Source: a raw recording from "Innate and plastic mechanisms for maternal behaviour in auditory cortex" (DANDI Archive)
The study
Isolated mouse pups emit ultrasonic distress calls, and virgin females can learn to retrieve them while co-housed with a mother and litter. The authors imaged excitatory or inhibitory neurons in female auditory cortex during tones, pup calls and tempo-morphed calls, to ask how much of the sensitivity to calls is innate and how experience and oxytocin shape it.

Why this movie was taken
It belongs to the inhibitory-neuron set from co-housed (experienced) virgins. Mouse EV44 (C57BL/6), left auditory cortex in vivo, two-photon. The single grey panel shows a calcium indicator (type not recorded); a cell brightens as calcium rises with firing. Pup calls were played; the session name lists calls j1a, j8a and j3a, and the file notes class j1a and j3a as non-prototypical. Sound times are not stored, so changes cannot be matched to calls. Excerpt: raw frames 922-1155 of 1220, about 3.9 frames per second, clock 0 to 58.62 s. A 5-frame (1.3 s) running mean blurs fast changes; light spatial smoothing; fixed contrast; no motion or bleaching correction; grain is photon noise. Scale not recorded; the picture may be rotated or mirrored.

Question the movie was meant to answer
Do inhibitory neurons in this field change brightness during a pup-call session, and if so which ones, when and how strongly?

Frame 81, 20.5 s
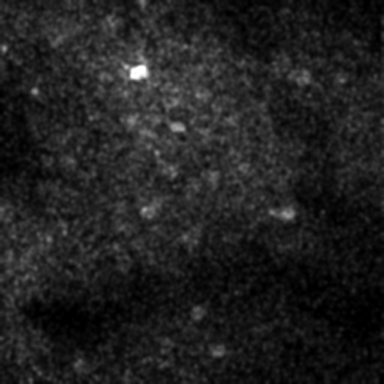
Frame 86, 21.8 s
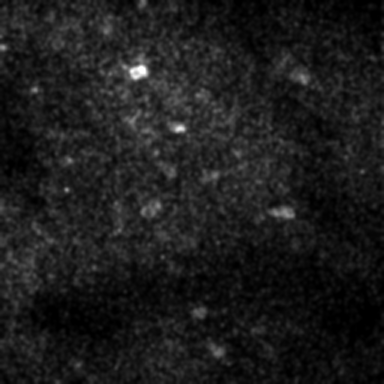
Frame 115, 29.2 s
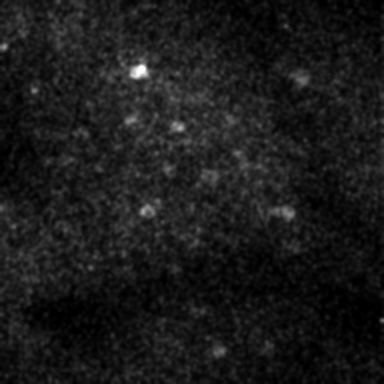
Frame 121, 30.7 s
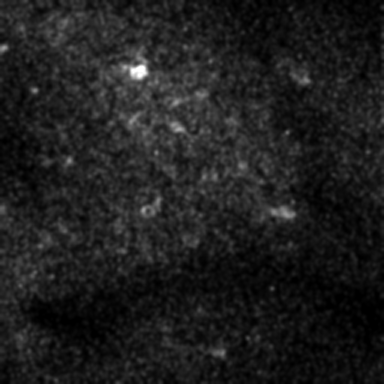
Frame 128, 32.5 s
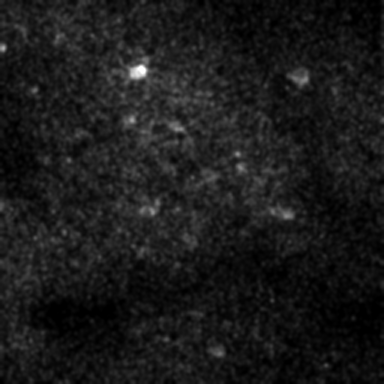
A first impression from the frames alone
A rhythmic mesh signal about every 10.2 s that does not shrink with repetition and is not followed by the somata in view. Seen: the mesh rises near 20.7, 30.7, 41.5 and 51.2 s, with an earlier peak near 10.5 s. The last rise is at least as large as the first. The dark vessel areas appear to stay dark during the rises, which argues against stray light at each trial. No named soma brightens reliably with it. Established: mesh signal pools many processes and can be more reliable than single somata. Inference: a repeated sound probably drives inputs, or dendrites of cells outside the plane, and there is no obvious habituation over these cycles. Size differences between cycles could reflect different call types.

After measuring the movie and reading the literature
Neural mesh flares on hidden 10-second clock
In one field of a female mouse's auditory cortex, the fine mesh of labelled inhibitory-cell branches brightened on five of five 10.24-second cycles, probably when pup calls played, while at most 2 of 20 cell bodies kept that timing; the clip cannot show whether the response fades with repetition.

Two needed tests could not be run: the movies contain no silent trials and no sound log, so sound itself is inferred, and early trials are missing, so habituation cannot be judged.

What is seen is a field-wide brightening of the inhibitory mesh every 40 frames, 10.24 s. It occurs on 5 of 5 cycles, each above the 95th percentile of off-phase steps, with sizes of 8% and then 15-25%. Five of six sizeable peaks lie 4-6 frames after a raw frame number divisible by 40; the sixth, at frame 940, lies off the clock during an episode of image shift.

The raw frame numbers give an independent test. Clip 593 from the same mouse steps up on 6 of 6 cycles and clip 548 from another mouse on 3 of 5 measured cycles, at the same phase, although each was cut at a different start. The five movies other than this one share the phase with p = 0.0004; three of them are weak, with p = 0.10 on their own for the best phase. File lengths of 20 + 40n fit 40-frame trials. A trial clock is close to certain; pup-call playback is the natural reading, with arousal or movement triggered by the call as untested rivals.

The rise is not stray light: vessel shadows gain 8% of the neuropil's absolute change, though they do brighten a little. It is not gain: four bright, unclipped somata change by -5 to +3%. Regressing out in-plane shift leaves the rhythm, but shift explains 43% of the clip's neuropil variance, and z movement was not measurable. The earliest peak sits on that movement and is the least secure.

Somata mostly fail to follow in this field: 1-2 of 20 keep the timing, about chance, against 62% of soma-sized mesh disks, so area averaging alone does not explain the contrast. One small cell responded on two trials. This is not a general rule. In clip 593, 12-18 of 35 somata follow, depending on surround subtraction. The mesh probably pools arbors of many cells, some outside the plane; which ones is untested.

The statement about no habituation should be dropped. These are trials 24-28 of about 30, call types are unknown, and the measured steps go from 47 to 37 units while prominence goes from 0.28 to 0.30.

The nearest paper opened, PMC5519560, already shows neuropil more reliable than neighbouring somata in visual cortex. What remains new is the inhibitory, auditory, pup-call setting. The source paper's text could not be opened. The practical gain is that missing trial times can probably be recovered from the mesh in some files, and only where it locks clearly (this movie, 593 and 548).

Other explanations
1. Light leak or gain change: about 0.03. A leak would add equally to vessels (ratio 0.08). A gain change would lift bright somata 15-25%; four of those measured changed by -4.9 to +2.8% (301,77; 218,350; 150,211; 286,212), and the brightest, near the display ceiling, by 3.0%.
2. Sound-evoked movement or z shift as the main cause: about 0.08. The rhythm survives regression on image shift, but z shift was not measurable; image correlation falls by 0.02-0.045 on trials 25-28, which could be z shift or the mesh rise itself; and motion accompanied raised mesh at 1-12 s.
3. Arousal or uninstructed movement triggered by the sound: about 0.12; needs behaviour data.
4. Chance or free-running rhythm: below 0.02, because phase is shared with other files (p = 0.0004 without this movie).

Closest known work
Nearest: PMC5519560 (opened in passages): two-photon in mouse V1; neuropil responses to repeated stimuli are stronger and far more reliable than adjacent somata (Fano factor 5-20 times lower), even in small patches. Same: reliable stimulus-locked neuropil beside unreliable somata. Differs: vision; Oregon Green BAPTA or GCaMP6s, not an inhibitory-only label. Left as new: only the setting (inhibitory label, auditory cortex, pup-call session).
PMC6338468 (opened in passages): neuropil of labelled striatal cholinergic interneurons as a readout of collective spiking. Differs: striatum, microendoscope, no sound.
PMC8387235 (opened in passages): photometry of pup-call responses in left auditory cortex of co-housed virgins; pooled GCaMP6s signal, no split of mesh and somata.
PMC5767681 (abstract only): two-photon study in auditory cortex on habituation and fear learning; no result compared here.

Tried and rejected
Processing: a 5-frame mean and 1.1 px blur cannot create a 40-frame period; they blunt peaks and blur onset by about 0.5 s each way. Contrast is fixed and was inverted before measuring. The excerpt (trials 24-28 of about 30) can create the look of no habituation, because early trials are missing. Projection: none is described; a single plane. No duplicate frames. Ceiling clipping 0.03% of pixels; 5% of vessel pixels at the display floor, slightly understating vessel change.
Area averaging as the reason the mesh looks more reliable: partly rejected; soma-sized disks still beat somata 62% to 5-10% here.
Surround subtraction hiding soma responses: changes 1 to 2 of 20 here, but 12 to 18 of 35 in 593 and 1 to 7 of 31 in 548; without subtraction, mesh light contaminates the cell, so these are bounds.
Suppressed somata: (178,128) looks suppressed in the map, but its drops lie within its own swings (null sd 208).
Somatic silence as a rule: rejected by 593.
A mesh rhythm in all movies: rejected; 3 of 5 are weak.
The first soma script failed on a formatting error and was rerun. The post-onset window (3-6 frames) was chosen after seeing peaks; the tests compare all 40 phases to allow for phase, not width.

